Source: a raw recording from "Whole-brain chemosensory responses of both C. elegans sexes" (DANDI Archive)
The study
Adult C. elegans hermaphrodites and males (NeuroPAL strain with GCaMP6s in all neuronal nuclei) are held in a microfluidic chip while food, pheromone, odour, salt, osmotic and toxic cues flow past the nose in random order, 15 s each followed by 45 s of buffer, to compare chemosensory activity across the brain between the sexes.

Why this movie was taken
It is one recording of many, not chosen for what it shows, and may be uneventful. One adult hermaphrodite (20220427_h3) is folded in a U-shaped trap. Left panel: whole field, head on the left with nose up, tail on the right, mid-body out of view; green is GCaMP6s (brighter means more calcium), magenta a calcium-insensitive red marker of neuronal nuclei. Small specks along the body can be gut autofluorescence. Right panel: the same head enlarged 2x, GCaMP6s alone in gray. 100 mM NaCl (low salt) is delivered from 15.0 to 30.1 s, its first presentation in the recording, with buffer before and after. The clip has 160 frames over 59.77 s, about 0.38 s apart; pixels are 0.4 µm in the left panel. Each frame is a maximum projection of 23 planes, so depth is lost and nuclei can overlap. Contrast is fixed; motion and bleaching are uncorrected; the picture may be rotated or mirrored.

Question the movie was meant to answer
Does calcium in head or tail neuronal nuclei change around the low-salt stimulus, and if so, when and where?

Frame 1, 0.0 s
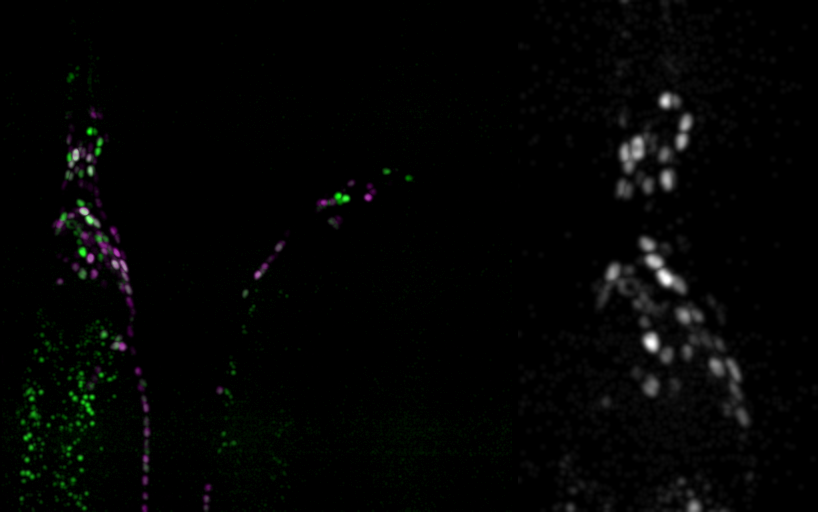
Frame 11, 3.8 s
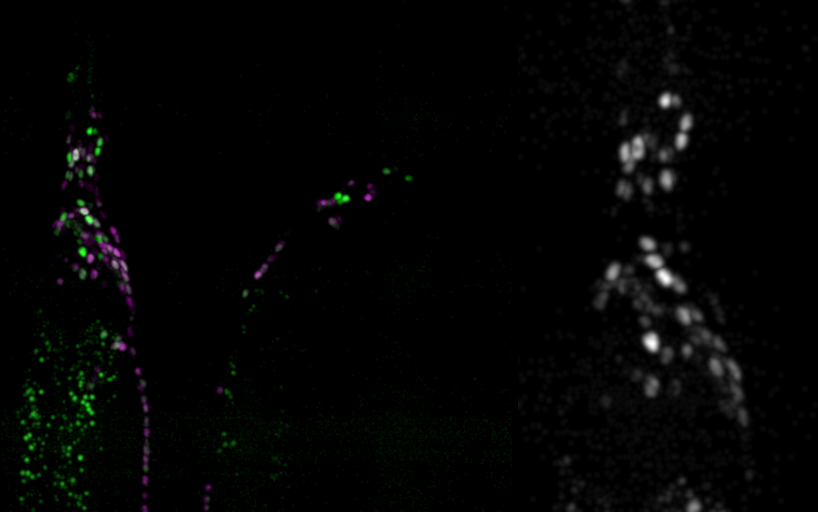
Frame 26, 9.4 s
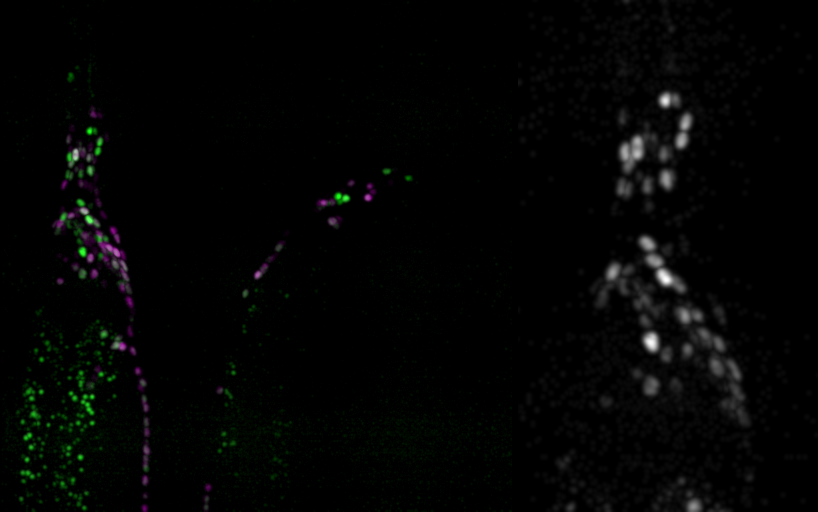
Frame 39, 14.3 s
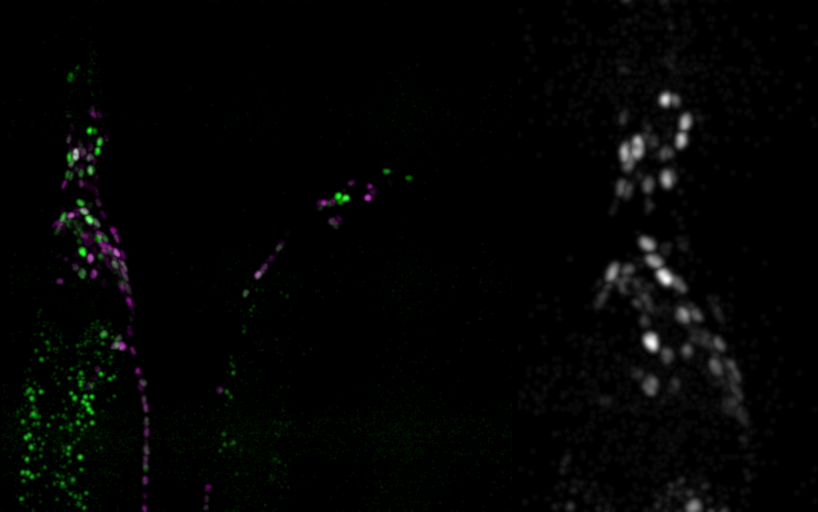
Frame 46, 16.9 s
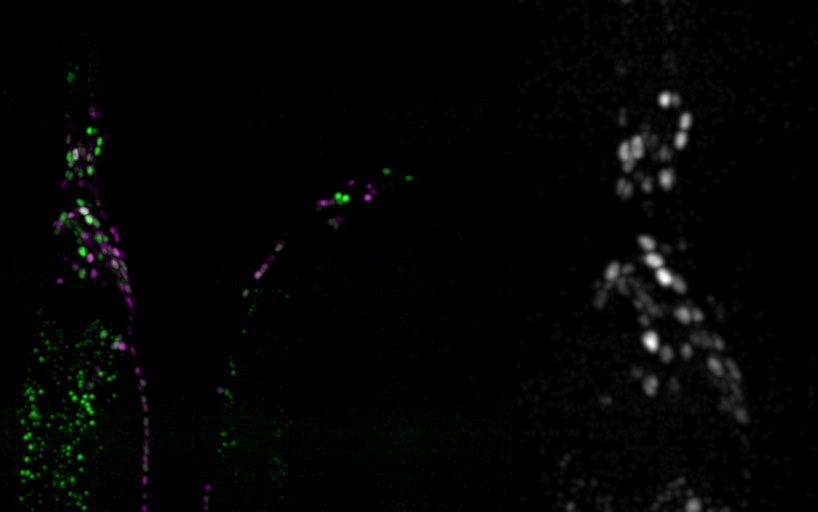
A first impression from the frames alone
The supposedly calcium-insensitive red marker follows GCaMP6s in the changing nuclei but not in touching neighbours. Seen: cord nuclei near the tail become brighter in the red marker between about 15 and 24 s and dim again later, in nearly fixed positions. From the notes: red changes reach two-fold or more in single nuclei while the head slides by about half a micrometre or less. Inference: simple GCaMP leakage into the red channel is hard to support, because the bright tail pair is strong in GCaMP6s with little red. Remaining options are local depth shifts, activity-linked changes in the nucleus (pH, volume), light-driven changes in the red protein, or channel processing. If the red signal follows activity, ratio correction would hide real calcium responses.

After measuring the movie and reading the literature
The magenta channel may be the calcium channel
In most nuclei that change, the channel shown as a calcium-insensitive red marker rises and falls together with the green calcium channel in all six worms examined, and the size of the changes suggests, without proving it, that the two colours were swapped when the clips were made.

In this worm, single nuclei in the ventral cord and ventral ganglion change severalfold in the channel presented as a calcium-insensitive red marker. A cord nucleus near the tail goes from 6.8 to 26.6 raw units between 14.7 and 30.8 s while shifting about half a pixel, and its green trace follows (r = 0.99). Across six movies, with nuclei chosen without regard to correlation, magenta follows green (r above 0.7) in 102 of 151 changing nuclei and 53 of 66 of those moving less than 2 pixels. The observation is real. Two neighbours of the tail nuclei change little, which is thin support for the contrast with neighbours.

The cause is untested. The deciding step, reading channel names and 3D volumes in the raw file, could not be done; the record's indicator and excitation fields are blank and the paper could not be read.

The pixels allow a weaker test. Motion in depth should scale both channels equally. A single fluorophore seen in two channels should add a fixed number of magenta units per green unit. The accounts separate in nuclei with low magenta-to-green ratio. There, magenta changes relatively more in 58 of 68, and the slope is nearer a shared value of 13 than the motion prediction in 43 of 68; 25 of 68 go the other way, and one movie mostly so. Gut specks follow the motion line, showing the measurement detects it.

If one fluorophore is shared, direction matters. The first reader rejected green-to-red leakage because a bright green tail pair has little red; that holds, with a shortfall near 100 units. The reverse was not considered: magenta as GCaMP6s with a small leak into a longer-wavelength marker shown in green. The tail pair is then a bright marker and barely changes, and subtracting scaled magenta steadies bright green nuclei in three movies, hardly in a fourth.

Evidence against the swap is substantial. Green is lower than a 1/13 leak allows in 198 of 360 nuclei, usually by less than half a unit, so background over-subtraction or a smaller leak must be assumed. The slope still rises somewhat with ratio (exponent 0.17 to 0.53). Gut granules are brighter in green. One nearly still nucleus in the buffer male changes in green without magenta.

I judge a channel swap about 75% likely, another mixture or projection motion most of the rest, and real modulation of the red protein about 4%. Because the plain-buffer male shows the same coupling, and onset steps do not exceed spontaneous ones there or in the salt movie convincingly, no salt response is claimed. In practice, neither channel of these clips should be taken as calcium-independent until the raw channel list is checked.

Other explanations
Probabilities are my estimates.

- Depth or motion in the max projection, about 7%. Predicts dR/dG = R/G. It fits 25 of 68 nuclei with R/G below 8 better than a slope of 13, so it contributes to part of the signal. Gut specks lie near that line in the same measurement. It explains poorly the near-stationary tail cord nucleus (0.56 px, fourfold R, twofold G), where the two channels do not scale together.

- Other channel mixture (both channels carry GCaMP plus marker, or dual excitation), about 9%. Fits the exponent between 0 and 1 and the nuclei with too little green.

- GCaMP6s truly green, leaking into red, about 3%. Needs R of at least ~13 x G; the tail pair has G 8.3, R 2.8 and G 8.0, R 7.9, a shortfall near 100 units, far beyond a background error.

- True calcium, pH or volume effect on the red protein, about 4%. Should scale with red content; it cannot be excluded from projections.

- Light-converted red GCaMP, about 1%. Converted protein responds less (90% against 220%, GCaMP3); here magenta responds more in most nuclei with ample green.

- Codec or display crosstalk, under 1%. R equals B exactly, near-zero green occurs beside saturated magenta, and gamma was inverted.

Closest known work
Nearest opened: PMC8367385 (fDNC), passages read. Same: NeuroPAL with nuclear GCaMP6s; CyOFP imaged with 488 nm excitation and 589-625 nm emission. That such a window would receive GCaMP's tail is my inference. Differs: the passages read do not report activity in a marker channel.

Others, passages opened:
- PMC9518861 (TMAC): GCaMP and RFP fluctuate together through motion; here the relation departs from motion in most nuclei where it can be told.
- PMC4575167 (GCaMP photoconversion): red calcium-dependent signal, but weaker than green.
- PMC11228852 (TWISP): NeuroPAL plus GCaMP6s; crosstalk concerns optogenetic actuators.

Left as new: nothing biological; only a likely labelling fault in these six clips.

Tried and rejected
- Could the processing have made it? Maximum projection can turn depth shifts into joint brightness changes; this probably accounts for part of the signal and cannot be removed without volumes. Averaging: per-plane smoothing and my 7-frame mean cannot couple separate channels. Excerpting: the relation is seen in six separate 60 s clips, each a short excerpt. Clipping and background subtraction affect low green and saturated magenta values.
- Fixed-aperture traces left 1-2 nuclei in other2 and other6; replaced by local tracking, then repeated without a correlation filter because that filter favoured my reading.
- A first slope summary mixed gut specks with neurons in other2 and other6 (medians 4.2 and 5.4).
- Green-only changers: 26 of 140 green-changing nuclei, 6 of 78 moving less than 2.5 px. Of those 6, five show small noisy green changes and one (other4 253,63) is substantial and unexplained.
- Stimulus timing: 17 of 63 main-movie nuclei step more than 30% at onset, but control times reach 16, and in the buffer male onset 21 against up to 20, so no salt response is claimed. Copper gives 12 of 55 against up to 11, so my earlier use of it as support is withdrawn.
- Channel misregistration: at most 0.4 px.
- Neurons were not named.

